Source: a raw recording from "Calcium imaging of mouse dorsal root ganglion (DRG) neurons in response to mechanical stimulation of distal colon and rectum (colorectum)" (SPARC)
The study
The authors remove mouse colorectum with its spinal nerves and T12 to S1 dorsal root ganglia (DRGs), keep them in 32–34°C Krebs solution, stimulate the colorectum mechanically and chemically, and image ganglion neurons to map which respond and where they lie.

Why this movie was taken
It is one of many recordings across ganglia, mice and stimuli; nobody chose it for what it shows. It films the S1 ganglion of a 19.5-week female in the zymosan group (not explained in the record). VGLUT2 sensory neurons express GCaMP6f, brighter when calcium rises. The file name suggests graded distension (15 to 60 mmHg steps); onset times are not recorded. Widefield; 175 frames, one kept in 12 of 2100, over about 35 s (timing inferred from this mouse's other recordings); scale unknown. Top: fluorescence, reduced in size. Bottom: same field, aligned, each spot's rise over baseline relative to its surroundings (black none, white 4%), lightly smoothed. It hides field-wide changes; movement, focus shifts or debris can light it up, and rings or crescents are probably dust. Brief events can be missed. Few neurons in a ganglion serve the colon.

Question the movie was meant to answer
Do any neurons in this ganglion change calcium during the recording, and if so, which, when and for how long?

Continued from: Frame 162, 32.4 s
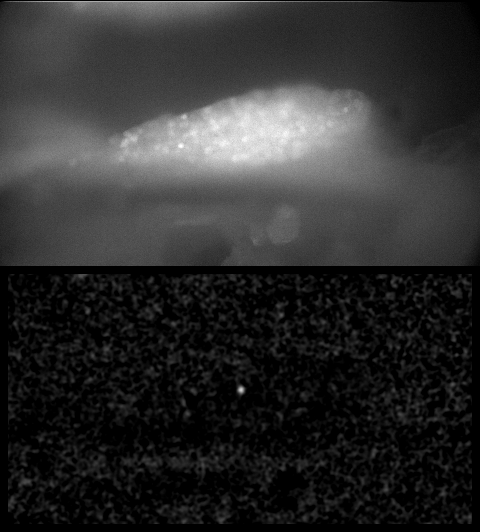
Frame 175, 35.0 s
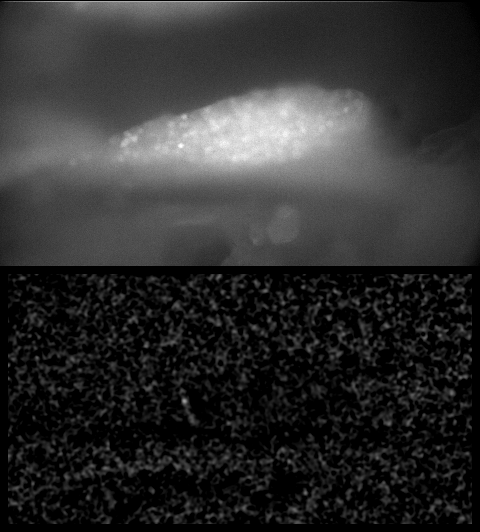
The mid-ganglion neuron very probably sustains its second bout with renewed spikes, then stops firing and clears its calcium. Its soma dims slightly at 32.8 to 33.2 s, rebounds to its strongest of this bout at 33.8 s, about four-fifths of the 26.1 s peak, then weakens at 34.2 s, is faint at 34.6 s and lost in the flicker by 35.0 s. Calcium was therefore raised for about 3 s, with a rebound as in the first 4 s bout. The final frame is noisier, so a weak remnant could be hidden.

The patch beside the brightest resting soma strengthens into an elongated streak from 32.8 s and outlasts the neuron's decline, so shared movement does not explain the neuron's signal. The streak's shape and its dark flank still favour a displaced bright cell.

One neuron thus responds clearly, at about 25 to 29.5 s, briefly near 30.2 s and from about 31.6 to 34.6 s, after weaker probable transients between 3 and 7 s. Two bouts about 6 s apart would suit an afferent answering successive stretches, but the early transients suggest it also fires sparsely outside them. Without stimulus times, its colonic identity stays unproven.

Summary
The S1 ganglion houses sacral sensory neurons, some of which carry signals from the colorectum. Gut stretch can open mechanically gated channels in their endings; spikes that invade the soma admit calcium, which GCaMP6f reports. One mid-ganglion neuron is active. It first gave small, brief rises of about 1 to 1.5%, at about 3.2 to 4.0, 4.8 to 5.4 and 6.2 to 6.7 s, and perhaps 8.5 to 8.7 s, which probably reflect single spikes or very few. It then stayed near baseline until 25.1 s.

The same soma brightened strongly at 25.3 s, peaked at 26.1 s near 4%, fell to just over a third by 27.4 s, rebounded from 27.8 s and faded by about 29.6 s. A brief response followed near 30.2 s, then a second bout from about 31.6 s, strongest at 33.8 s and lost in noise by 35.0 s. Rebounds within both bouts suggest renewed spikes outpacing calcium clearance. No neighbour clearly joined in. Other faint patches, often crescents with paired dips, mostly fit bright cells displaced as the preparation shifted, and the whole field dimmed by several percent from about 31.4 s without explaining the neuron's rise.

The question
Partly answered. Yes, one neuron in the middle of the ganglion very probably changes calcium: for about 4 s (25.3 to 29.6 s), under 1 s near 30.2 s, and about 3 s (31.6 to 34.6 s), with three weaker, probable transients before 7 s. The clearest frames are 25.3, 26.1, 28.8, 30.2, 32.4 and 33.8 s; 25.1, 31.4 and 35.0 s show it dark. Its round, soma-sized, fixed signal often changes independently of tissue movement. In another recording of the same ganglion, made during mucosal flow, a soma at the same place also fires, for about 9 s, which makes a real neuron the best explanation. Weak, brief, deep or field-wide responses could be missed, so other neurons cannot be called silent. No recorded stimulus shows what triggered this neuron or whether it serves the colon.

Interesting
1. The bouts may be answers to distension steps. The preparation sat displaced from about 12.7 to 17.1 s and 18.7 to 23.6 s, and the bouts begin at 25.3 and 31.6 s, so all four events start about 6 s apart. A second distension recording of this mouse's S1 ganglion shows four displaced holds at about that spacing, and published steps in this kind of preparation last 5 s (PMC6513768). The cell would then be silent at the two lower pressures and fire at the two higher, as a high-threshold afferent might. Confidence is moderate, because the tissue is not clearly displaced during the bouts. Gut contractions are less likely if the bath held nifedipine, as it did in that study. Logging pressure with the images would test this.

2. The same neuron fires both here and during mucosal flow, and also weakly early on. It may answer both stimuli, respond to pressure produced by the flow, or discharge spontaneously. In earlier work S1 had no afferents answering both stretch and flow (PMC6513768), so this is a guess. Repeated trials of each stimulus, a long unstimulated recording and retrograde labelling from the colon would distinguish these.

3. The brightest resting somata never show a convincing transient. They could express more indicator, hold high basal calcium through injury, or simply receive no stimulus. I am unsure which. Calcium-independent reference imaging, a viability dye and electrical stimulation of the nerve would help separate these explanations.

